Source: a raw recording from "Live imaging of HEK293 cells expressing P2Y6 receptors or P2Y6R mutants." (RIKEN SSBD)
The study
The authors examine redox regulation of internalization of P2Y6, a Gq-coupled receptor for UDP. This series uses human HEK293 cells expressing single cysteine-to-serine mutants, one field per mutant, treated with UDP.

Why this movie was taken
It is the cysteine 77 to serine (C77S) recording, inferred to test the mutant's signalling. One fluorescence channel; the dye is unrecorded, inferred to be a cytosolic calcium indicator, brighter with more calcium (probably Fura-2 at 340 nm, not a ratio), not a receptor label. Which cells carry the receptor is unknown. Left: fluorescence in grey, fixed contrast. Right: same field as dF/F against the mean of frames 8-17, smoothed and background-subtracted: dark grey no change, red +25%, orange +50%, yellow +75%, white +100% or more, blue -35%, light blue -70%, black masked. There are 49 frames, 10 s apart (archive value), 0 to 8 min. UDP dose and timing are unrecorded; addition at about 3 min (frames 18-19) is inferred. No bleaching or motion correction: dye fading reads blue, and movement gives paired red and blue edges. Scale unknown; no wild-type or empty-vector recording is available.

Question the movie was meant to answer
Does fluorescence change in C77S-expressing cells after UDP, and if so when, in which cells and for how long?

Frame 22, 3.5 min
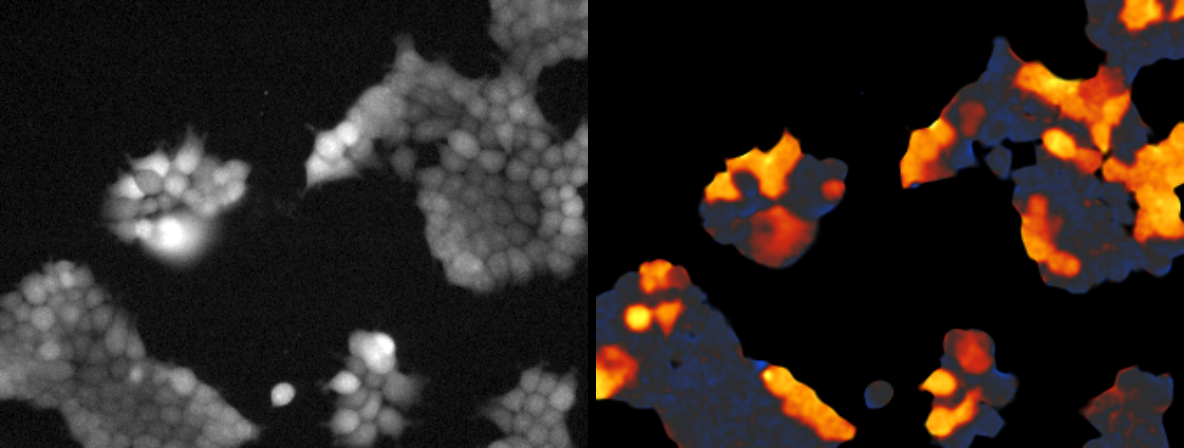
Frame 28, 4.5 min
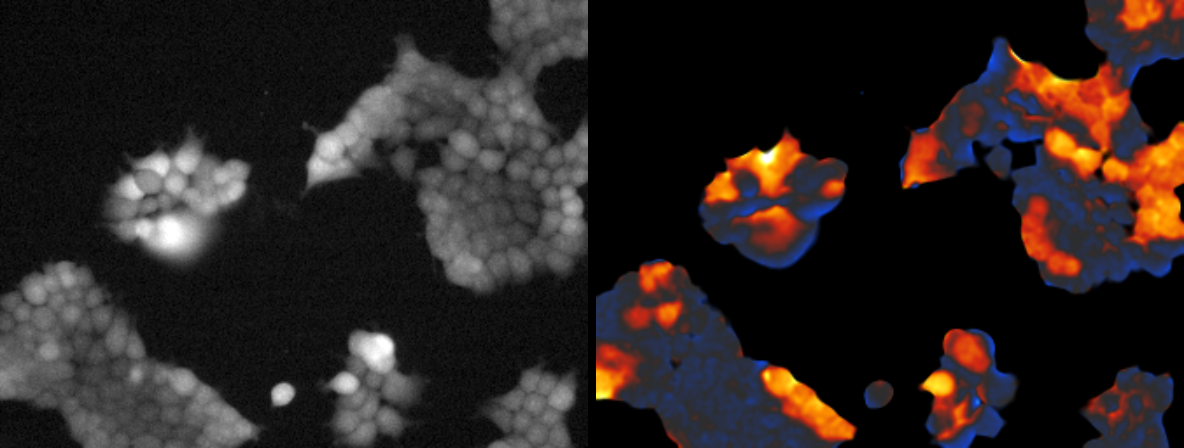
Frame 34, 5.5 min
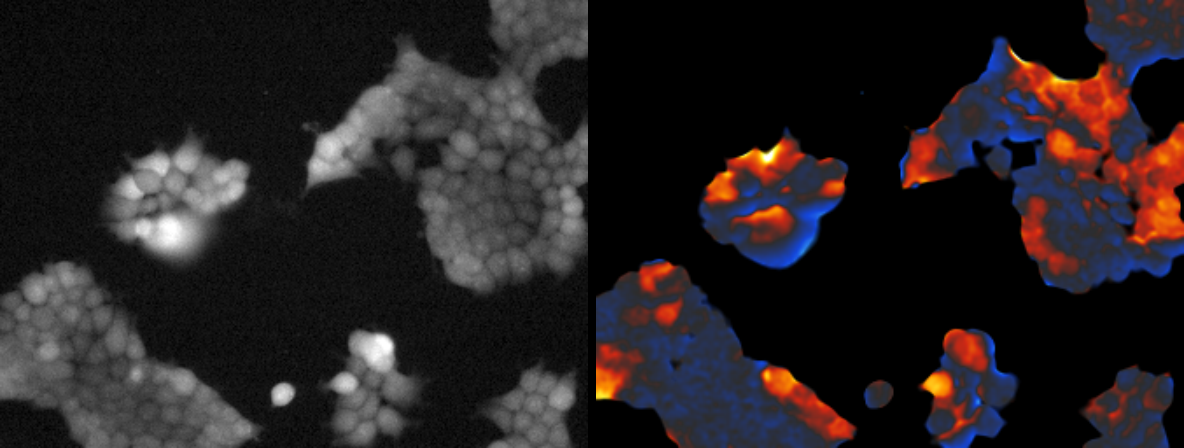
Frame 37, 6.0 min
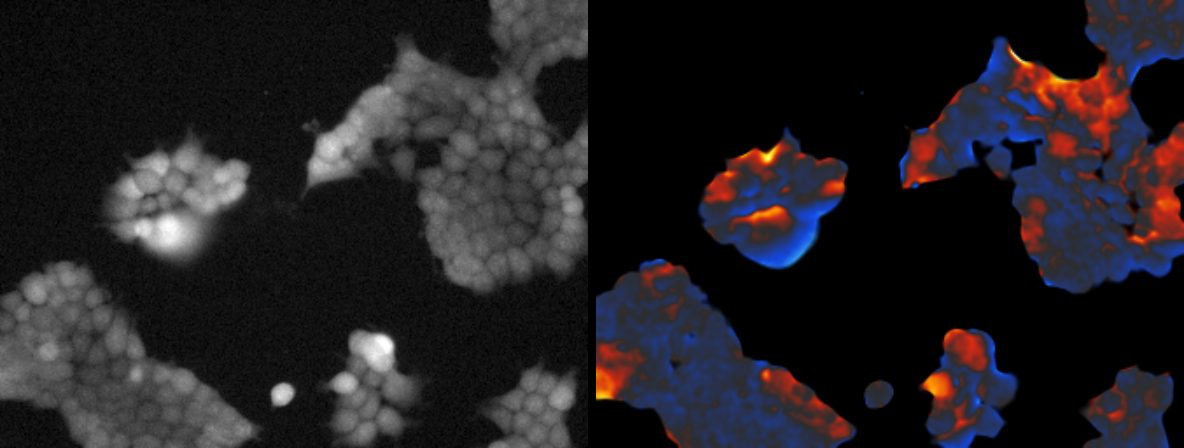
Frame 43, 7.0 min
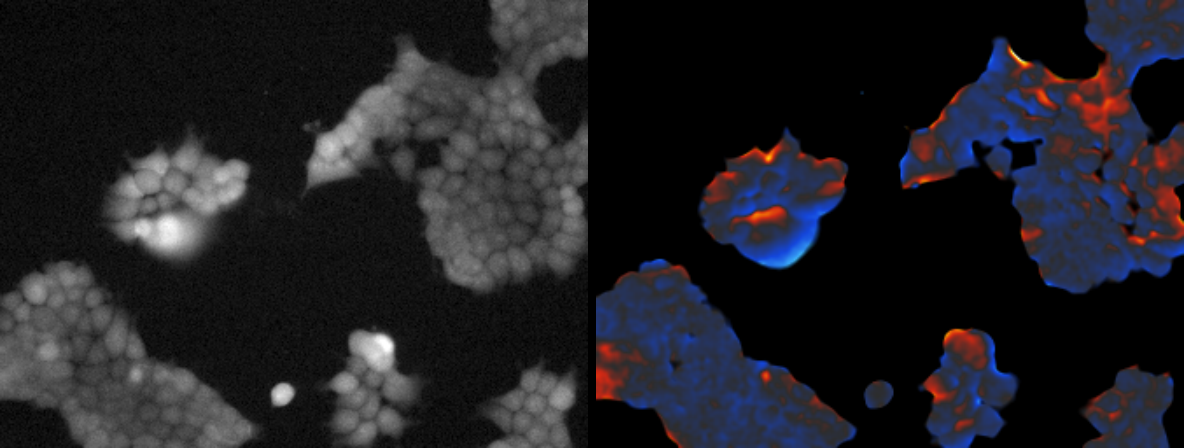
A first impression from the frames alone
Edge displacement after UDP is not whole-field drift, so the islands probably deform. Seen: at 2.5 and 2.8 min the lone rounded cell shows paired gain and loss like every island, so it reports stage shifts. From about 3.8 min strong standing edges grow on the upper border, the arm and the two clusters, while the lone cell shows little or no paired edge through 8.0 min. The earlier notes called these edges drift. The contrast points to local cell movement or shape change that begins or strengthens within a minute of the calcium rise. Known: calcium-calmodulin and Rho pathways drive actomyosin contraction, and P2Y6 has been reported to couple to G12/13 as well as Gq. Inference: responders may contract and pull on silent neighbours. Ordinary crawling, swelling or focus change could also do this, and the rounded mass was already moving before UDP.

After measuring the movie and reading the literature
Neighbours of calcium-responding cells shift towards them
In the minute after the calcium rise attributed to UDP, silent cells moved, on average by a fraction of a pixel, towards 55 of 74 groups of responding cells in five films, which suggests but does not prove that responding cells contract and pull on them.

Are the edges that grow on the C77S islands after UDP the microscope drifting, or the cells moving? The lone rounded cell is a usable marker: it gives no calcium response and, apart from jumps at frames 16 and 18, stays within about 0.4 display px. Registering to it removes much of the edge signal at those frames and leaves the late edges unchanged (upper border 0.580 to 0.582 of band pixels). The islands do deform. The observation is confirmed in C77S, with smaller cluster movement than implied and a rounded mass already moving before UDP.

The cause is less certain. No vehicle, empty-vector or inhibitor movie exists, so UDP dependence, contraction and pulling are inferred. What can be measured is direction, because each field mixes responders and silent cells. Silent patches near responders moved towards them at 0.18-0.30 px/min just after the rise, against -0.07 to +0.03 in the early windows before it. By responder group the movement was towards the responders in 55 of 74 after and 27 of 74 before. Scrambled responder maps matched the real value in 1.5% or fewer of draws in C77S, C220S and C148S, but in 6-7% in C159S and C52S. C52S is the weakest: 9 of 16 groups, less at a stricter threshold. Nineteen groups do not fit.

Could processing produce it? The raw data are 8-bit, gamma-adjusted and enlarged, and displacements are below one camera pixel. Three-frame averaging and brightness change can mimic motion, and do so inside responders: flow there converges 3.1-5.6% a minute but brightness alone gives 0.7-2.0%. Where responders were excluded and gain fitted, the brightness-only control gave 0.01-0.06 px while an imposed pull was detected, and a wider exclusion margin changed little. Averaging cannot create a direction that points at responders.

Contraction of responders is the best reading, about 70%. Focus change, addition flow, spreading and active movement of silent cells remain possible contributors. Outlines near responders move inward in three movies but outward in two, and the C77S upper border creeps outward. Smoothing of ruffles and beads on a fibre are seen in one field only. Calcium may mark receptor-bearing cells rather than drive the motion: the nearest known case, NK1R in HEK293, contracts through Rho/ROCK independently of calcium; GPR55 rounds HEK293 through RhoA/ROCK, and force transfer between cells is known.

The source paper was not readable; its record says nothing on shape. What is left as new is small: displacement of silent cells towards UDP-associated calcium responders. Vehicle, empty vector, a ROCK inhibitor and calcium chelation would decide it.

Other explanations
1) Stage drift: excluded for the late C77S edges; it does explain edges at frames 16 and 18.
2) Brightness read as motion: substantial inside responders; too small in responder-excluded patches (0.01-0.06 px); result holds with a wider 9-px margin (0.18-0.28 px/min).
3) Focus change (about 7%): sharpness dips in C77S (0.96), falls in C148S (0.91), is near flat in C220S and C159S and rises in C52S (1.11). No single focus change fits all, but it could contribute.
4) Crawling, spreading or earlier movement (about 8%): fits the rounded mass, C52S spreading and the outward upper border; does not fit the timing and direction of 55 of 74 groups.
5) Flow or osmotic effect of the addition (about 8%): not expected to point at responders, but untested without vehicle.
6) Responder swelling: predicts the opposite sign for neighbours.
7) Silent cells actively moving towards responders, or shared island mechanics because responders often lie at edges (about 7%): not excluded; sham maps only partly control for position, weakest in C159S and C52S.

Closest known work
Nearest: PMC3179504 (opened, excerpts). Substance P on NK1R-HEK293 causes rapid cell body contraction, some cells detaching while keeping contact with neighbours; Rho/ROCK/MLCK-dependent, Gq- and calcium-independent; blebs from 2 min. Same: agonist-driven contraction of HEK293 within minutes. Differs: receptor, stronger response, and no neighbour displacement mapped against calcium in the passages read.
PMC9504244 (opened, excerpts): GPR55 in HEK293, RhoA/ROCK rounding maximal at about 5 min, absent in empty-vector cells; different receptor.
PMC3443220 (opened, excerpts): same NK1R system, ROCK-dependent, calcium-independent blebbing.
PMC10511242 (opened, excerpts): optogenetic RhoA in one cell of a pair changes the receiver's force; engineered trigger, and the receiver responds actively.
PMC7794727 (opened, excerpts): review citing P2Y6-G12/13 signalling in pressure-overload fibrosis; no HEK293 contraction in the passages read.
Left as new: movement of silent cells towards calcium responders after UDP in HEK293 expressing P2Y6 mutants.

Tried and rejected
Flow RMS against baseline jumps at frame 19 from brightness. Flow across onset is matched by the brightness synthetic. Outline shrinkage is not general: edges near responders move inward around the rise (-0.16 to -0.19 px in C77S; -0.19 at 19-21 to 25-27 in C220S and C148S) but outward in C159S (+0.14) and C52S (+0.10). Upper-border creep is outward; straightening versus spreading unresolved. C220S moves slightly away from responders before the rise (-0.06 to -0.07 px/min), part of which may be slow settling. Windows at 37-39 to 43-45 still show slight movement towards responders in C220S, C148S and C52S (0.04-0.06). Distance falloff is not monotonic in C159S. Imposed-pull control was not a calibration of size. Block-rotation p values assume independent 50-px blocks; sham maps are the stricter test.

